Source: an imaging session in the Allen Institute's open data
# A motor cortex neuron that grew quieter while the rewards kept coming

One neuron in a mouse's motor cortex was given control of a water port. The brighter its calcium signal, the faster the port slid towards the mouth. Such a neuron usually becomes more active within minutes. This one did the opposite. It burst 11 times a minute before the task, drove a run of quick early successes, and then settled at a third of its resting rate.

For five minutes this cost the mouse time but hardly any rewards, because flicker in the measurement was enough to carry the port home. Then the cell's baseline dimmed by 6%, and most trials failed. Meanwhile, cells that had been active together at rest fell quiet or went their own ways, and a few cells favoured particular parts of each trial: waiting, starting to lick, and drinking.

## The circuit and the task

The cells lie 150 µm deep in primary motor cortex, in the upper part of layer 2/3. Excitatory neurons in this layer combine sensory and long-range input, excite one another, and drive the deeper neurons that send commands out of the cortex. In this ten-month-old, water-restricted male mouse, excitatory neurons carried the calcium indicator GCaMP8s, tethered to ribosomes to keep it in the cell body. Such tethering reduces stray signal from surrounding fibres, but tends to make cells dim (Grødem and colleagues, 2023).

Thirty-two hand-picked cells were followed by two-photon microscopy at 58 frames per second, for 104 seconds of rest and then for 63 trials over 12.6 minutes. "Rest" means only that no task was running. A "burst" here is a brief calcium rise of at least 4.5 times the noise, probably several spikes. Single spikes would mostly be missed.

Each trial began with a tone. Whenever the chosen cell, the conditioned neuron, was brighter than a fixed threshold, the port advanced at a speed proportional to the excess. If it covered 7 mm within 10 seconds, a lick released water. After a reward, the next trial waited three seconds and then until the cell had been quiet for 0.2 seconds. The mouse's training history is not recorded.

In other mice on a version of this task, the conditioned neuron's activity roughly doubled within 40 trials, success rose, and most of the port's travel came from a burst in the last second (Daie and colleagues, 2026, preprint).

## The conditioned neuron lost activity

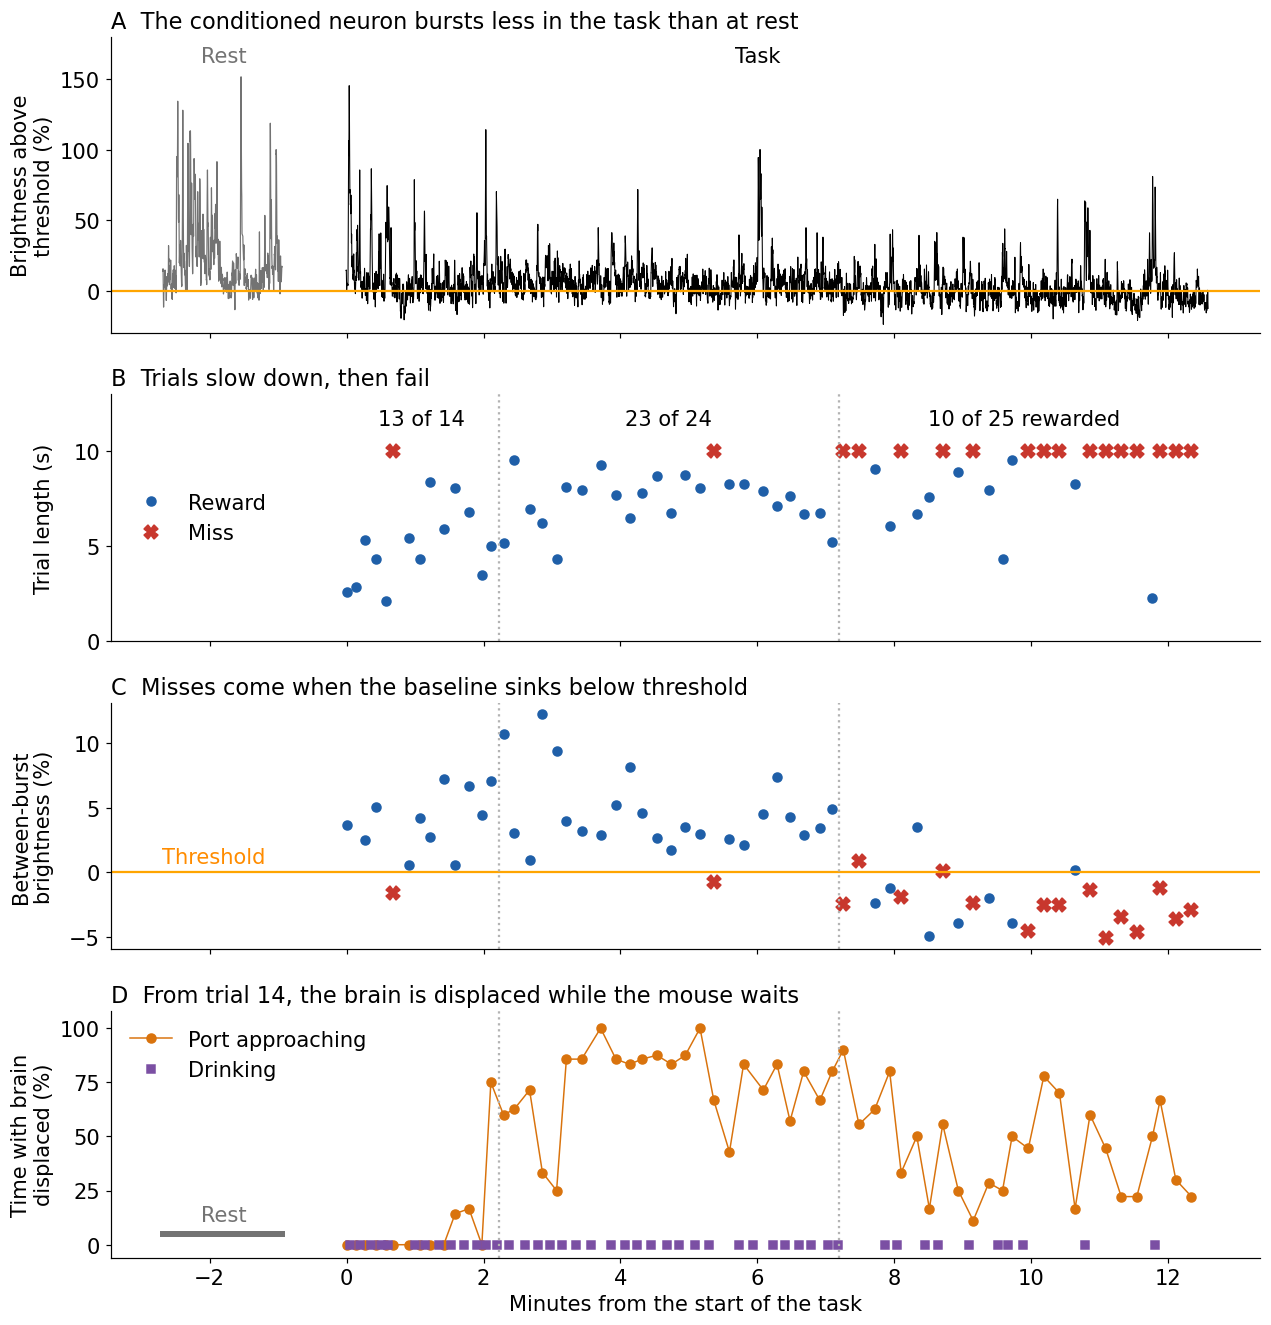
The session had three stages, with boundaries chosen by eye (panel B). The mouse won 13 of the first 14 trials, and the median trial took 5.2 seconds. It won 23 of the next 24, but the median lengthened to 7.8 seconds. It won only 10 of the last 25.

The conditioned neuron (panel A) burst 11.1 times a minute at rest, 6.5 times a minute in the first 14 trials, and 3.7 times a minute afterwards. Its bursts also shrank, from a median brightening of 56% in the early trials to 39% later. Looser and stricter definitions of a burst gave the same ordering. Two thirds of the resting bursts came in one 35-second run, but no stretch of the task as long as the rest period exceeded seven a minute. There was no further trend from trial 15 onwards.

The cell also did not time its activity to the tone. With its trace slid to arbitrary times against the trials, the average trial would have lasted 7.6 seconds, the same as with the true timing. Its resting activity would have done better than its task activity, winning every trial in a median of 3.8 seconds. Much of that advantage came from a brighter baseline at rest. Without it, the resting activity would have won 80% of trials, against the 73% actually won.

The neuron had not simply drifted out of view. In the twelfth minute it produced a burst of 91% and won a trial in 2.3 seconds. It was probably just receiving the necessary input less often.

## Most rewards needed no burst

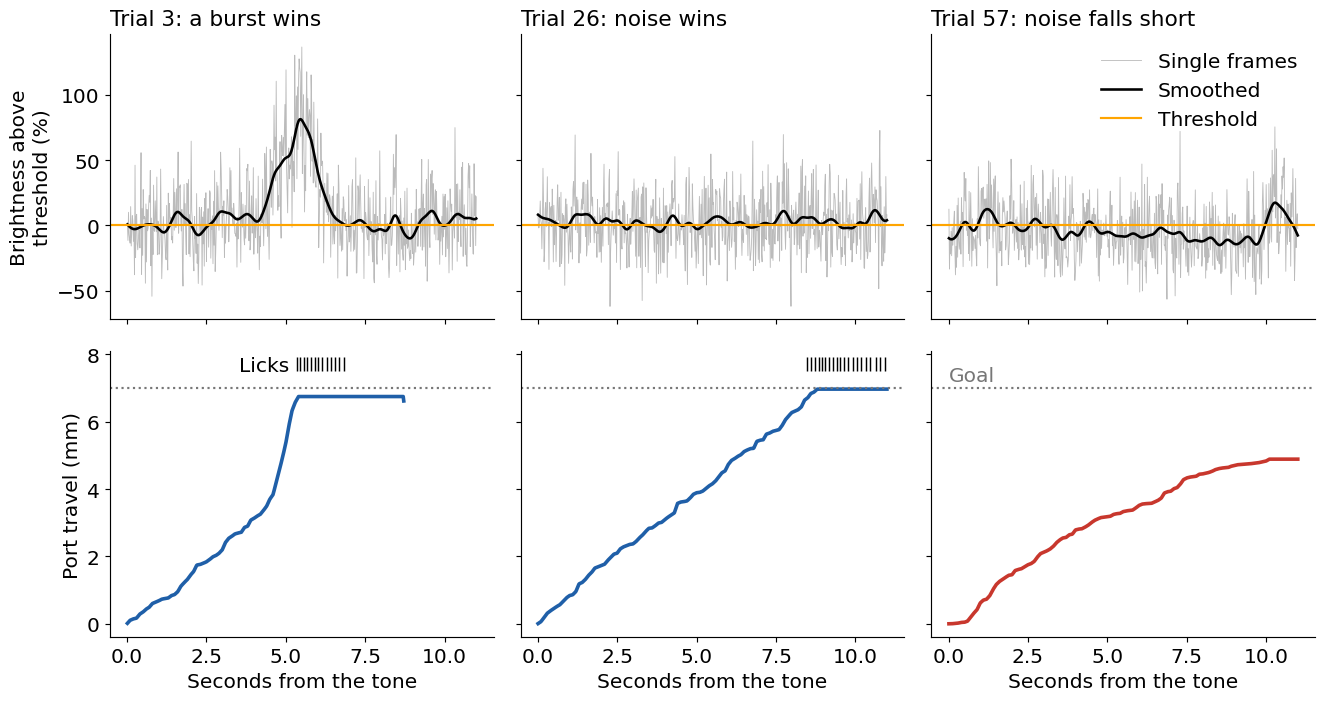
The three trials above show why silence cost so little. The threshold lay almost exactly at the cell's baseline, and single frames scattered around that baseline by about 21%, as expected when few photons are collected. Every upward flicker pushed the port forward, and no downward flicker pulled it back. This ratchet moved the port at about 0.9 mm per second through the first 38 trials. Winning required only 0.7.

Bursts supplied 33% of the port's drive in the first stage, 3% in the second, and 14% over the whole session. Nineteen of the 46 rewarded trials contained no detectable burst. The last second before arrival accounted for a median 37% of the journey in the first stage and only 12% later, about what a steady creep would give.

Replaying the cell's signal through the port's rule reproduces the outcome of 60 of the 63 trials and yields 45 rewards. With every burst removed, it still yields about 40. The losses fall in the last stage, where at least half of the ten wins needed a burst. With the bursts kept but the frame-to-frame flicker smoothed away, the replay yields 16. Undetected spikes may contribute to the baseline, but noise did more to secure rewards than bursts did.

This may be why the cell was not strengthened. Learning from reward is generally thought to require that outcomes be better when a cell fires than when it does not, and for 38 trials bursts hardly changed whether water came. Yet early bursts saved about 2.6 seconds per trial, more than the 0.9 seconds that learning saved in the published study.

## A small dimming ended the run of success

The late failures look like a mouse giving up, but the mouse was still eager. It collected all 46 rewards within about 0.2 seconds of the port's arrival. It licked a median 21 times in the three seconds after late rewards, compared with 14 times after early ones. On trial 61 it made 19 licks at a port that had stopped just short and gave nothing.

Nor did the conditioned neuron burst less during the failing stage. It burst about four times per minute of trial time, against one or two in the successful middle stage, although these counts are small.

What changed was its brightness between bursts, which slipped from 4% above threshold to 2% below (panel C of the first figure). The creep slowed to 0.63 mm per second, just too slow. As the port's rule all but dictates, the mouse won 36 of 38 trials in which this baseline was above threshold and 6 of 21 in which it was below. Bursts nearly filled the other four. Restoring the lost 6% in a replay turns all of the last 25 trials into successes.

The cause of the dimming is uncertain. Fifteen nearly silent cells changed by between −6% and +6% over the same interval, so a slow shift of tissue or focus could produce a change of this size. Those cells predicted less than half of the trial-to-trial variation in the conditioned neuron's baseline, so a loss of low-level firing remains possible.

## The mouse changed how it waited

The brain's position, measured once a second, gives an indirect view of behaviour (panel D of the first figure). In the early trials the brain slid sideways by about 5 µm around the first lick. It was displaced in this way for only 8% of the port's approach, close to the 5% seen at rest. From trial 14 the shift began earlier and was held, filling 75% of the approach in the middle stage and 45% in the last. During drinking the brain returned to about its resting position.

A shift tied so closely to the trial probably comes from the mouse's own movement. One guess is that it began holding a posture, or reaching with its tongue, while the port was still far away. No video was available to check. The change came just as the quick wins ended, so differences between early and later trials may reflect different behaviour.

The shift did not merely hide the conditioned neuron. After trial 14 the cell burst 3.4 times a minute with the brain displaced and 4.1 times with it in place, and the late dimming appeared in both positions.

## The cells that were busiest at rest also faded

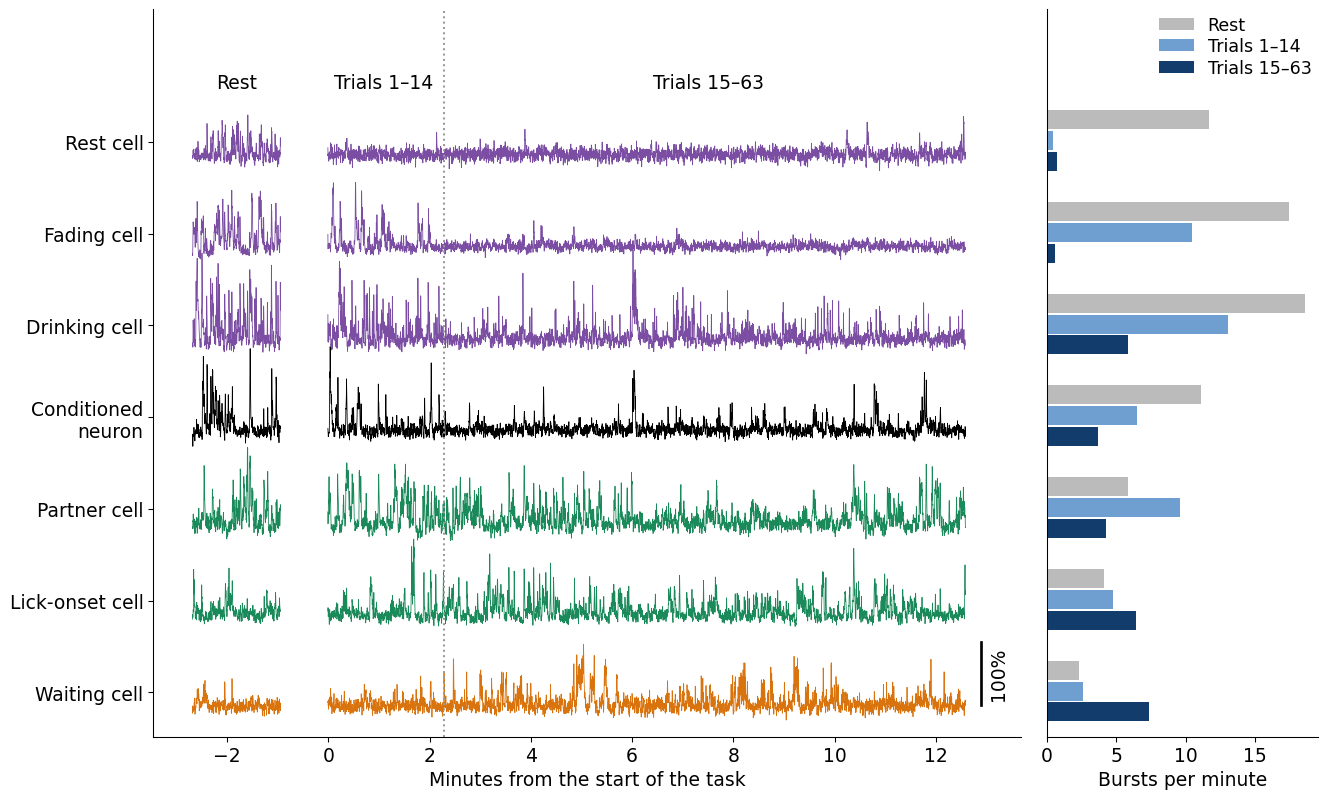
The figure shows the conditioned neuron with six other cells, named for their behaviour. The top three were the busiest cells at rest, and each tended to be active with the conditioned neuron then, with correlations of 0.21 to 0.37.

All three lost activity, each on its own schedule. The rest cell dropped from 11.7 bursts a minute to 0.4 as soon as the task began. The fading cell went from 17.5 at rest to 10.4 in the first stage, and then almost stopped, at 0.6. Its run of bursts ended two minutes into the task, just before the mouse changed how it waited. The drinking cell fell from 18.6 to 5.8. These three and the conditioned neuron account for about four fifths of the fall in total activity among the active cells, from 104 bursts a minute at rest to 46 after trial 14.

The cells also became more independent. The mean correlation between active cells fell from 0.12 to 0.03. Bursts in different cells coincided within a quarter of a second 1.9 times as often as chance at rest, and 1.3 times as often in the task. The conditioned neuron's correlation with each of the three declining cells fell to 0.1 or less. It kept one clear partner, with a correlation of 0.38 at rest and 0.24 in the task.

The field did not dim or fall silent as a whole. The waiting cell tripled its rate, from 2.3 bursts a minute at rest to 7.4 after trial 14.

A change of brain state is a plausible mechanism. In deeper layers of mouse motor cortex, the shift from quiet wakefulness to movement damps the voltage fluctuations that make some cells fire, while giving other cells extra excitation (Schiemann and colleagues, 2015). Something similar may have happened here, although arousal was not measured. If so, a neuron that looks like a good candidate at rest can depend on input that the task itself takes away.

There are two rivals. Cells singled out for being busy in one short period tend to look quieter in the next. The focus also probably shifted, since the four declining cells had baselines 8–12% lower in mid-task than at rest, and some silent cells changed as much. That may have hidden small bursts, but shrinking the resting signals by 30% still leaves all four cells above eight bursts a minute.

## A few cells mark the start of licking

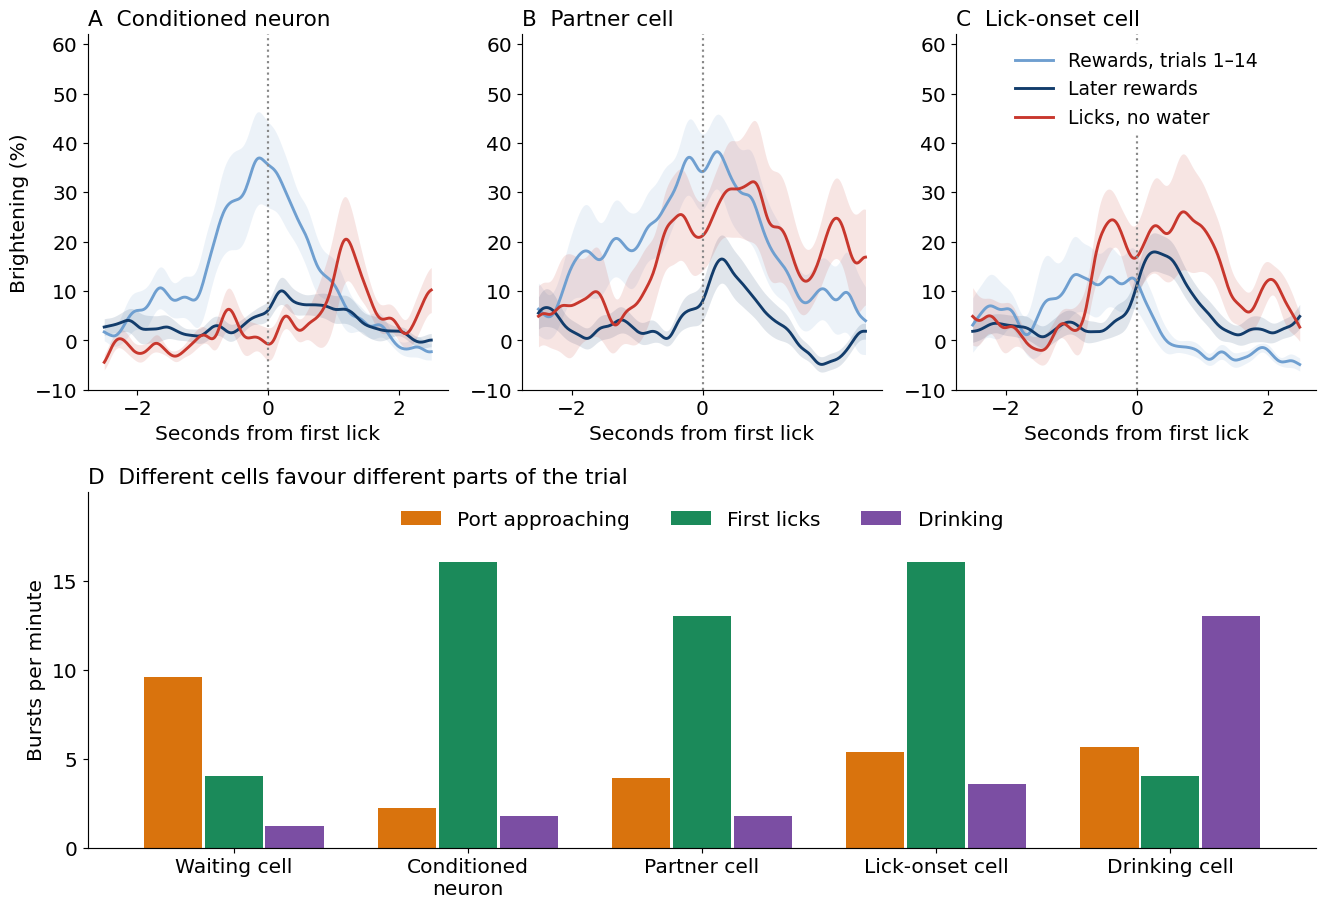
The clearest event for this circuit was the start of licking, which on rewarded trials nearly coincided with the water. In the half second after the tongue first touched the port, four of the 32 cells were on average 6–15% brighter than two seconds earlier, each well beyond chance (p < 0.001). They were the conditioned neuron, its partner, the lick-onset cell and one weaker cell. Their average responses peaked 0.2–0.4 seconds after contact and faded while licking continued, at about seven licks a second, for some 3.5 seconds. Each produced a detectable burst on only a sixth to a third of rewarded bouts.

For the conditioned neuron, most of this peak is built into the task, because a burst brings the port within reach. Activity with arbitrary timing would produce an 11% brightening around the port's arrival, against the 16% observed. The small remainder (p = 0.02) came from the first stage.

What happened just before the lick changed during the session (panels A–C, where shading shows standard errors). In the first stage, the conditioned neuron and its partner were already about 34% above baseline in the half second before contact. In later trials they were only 3% and 5% above it. About half of the early lead is again built in, since bursts ended many of those trials. The lick-onset cell's brightness after contact went the other way, from 5% to 18% above baseline, but that could be chance (p = 0.08).

Water did not seem necessary for the lick-related activity. On eight failed trials the port stopped close enough to touch, and the mouse licked it for nothing. The partner and lick-onset cells became 19% and 18% brighter than two seconds earlier (p = 0.02 and 0.01), while the conditioned neuron did not respond reliably. Their rise began before contact, so it may reflect reaching for the port. On the nine failures without contact, neither of the two changed reliably. Against a purely motor reading, their responses were weak and inconsistent in the short gap before water on the 16 rewarded trials when the tongue arrived early.

Other cells preferred other parts of the trial (panel D). The waiting cell burst 9.6 times a minute while the port approached and 1.2 times a minute during drinking. The drinking cell burst 13 times a minute during drinking and 5.7 during the approach. These preferences held in both odd and even trials. The drinking cell seems to have been quieted by waiting more than excited by water: in the first stage it burst about 14 times a minute in both periods, and only its rate during the approach then fell.

The waiting cell had just the timing that the task called for. Its rate during the approach rose from about 2 to 11 bursts a minute after the first stage, when the mouse changed how it waited. But it was nearly uncorrelated with the conditioned neuron (0.04), and its activity earned nothing.

## Activity is sparse and comes in episodes

Only 18 of the 32 cells produced ten or more bursts in the whole recording. Seven cells produced 69% of the 679 bursts in the task. The median active cell burst 1.5 times a minute, and for two thirds of the time no cell was above the burst criterion. Because the cells were hand-picked, these fractions need not hold for the whole layer.

A typical burst brightened its cell by 45% and lasted a little over half a second at half height. The largest reached 138%. Bursts came in clusters: 36% followed the same cell's previous burst within three seconds. Random timing would give 20%, or 27% allowing for minute-to-minute changes in rate.

Such sparseness is usual in layer 2/3, where inhibition is thought to keep most cells below firing threshold. The clustering suggests that slowly changing input lifts a cell into a responsive state for seconds at a time. Sparseness may also limit learning: in two thirds of the later trials, the conditioned neuron offered no burst to reinforce.

## Most field-wide responses were movement of the brain

At face value, far more cells seemed to follow the task. When the port withdrew, about 0.7 seconds before each tone, roughly half of the 32 changed brightness. Some brightened and others dimmed, including cells that never burst, with a shared jolt peaking about a quarter of a second after withdrawal began. Eleven cells changed during drinking, when the brain slid back from its displaced position.

Changes of opposite sign in silent cells are what tissue displacement produces. With the fluctuations shared by the nearly silent cells discounted, no withdrawal or drinking effect on mean brightness was much larger than 5%. The mouse probably flinched or braced as the port left, and the microscope's automatic refocusing seems to have added fluctuations of its own. The tone itself produced no detectable rise in any active cell.

The bursts are a different kind of signal. They were large and almost always upward, with 860 rises against four comparable dips. The shared fluctuations have been discounted in all the burst rates, response sizes and correlations given in earlier sections.

## What this session supports

In this one mouse, the conditioned neuron became less active, most rewards did not require its bursts, and a small baseline change was enough to explain the late failures. Its neighbours were sparse and grew more independent in the task, and a few followed waiting, the start of licking, or drinking.

That a change of state or behaviour quieted the cell, and that nearly free rewards kept it from being strengthened, are interpretations. A direct test would raise the threshold above the noise, so that only bursts move the port, and ask whether the same neuron then learns.

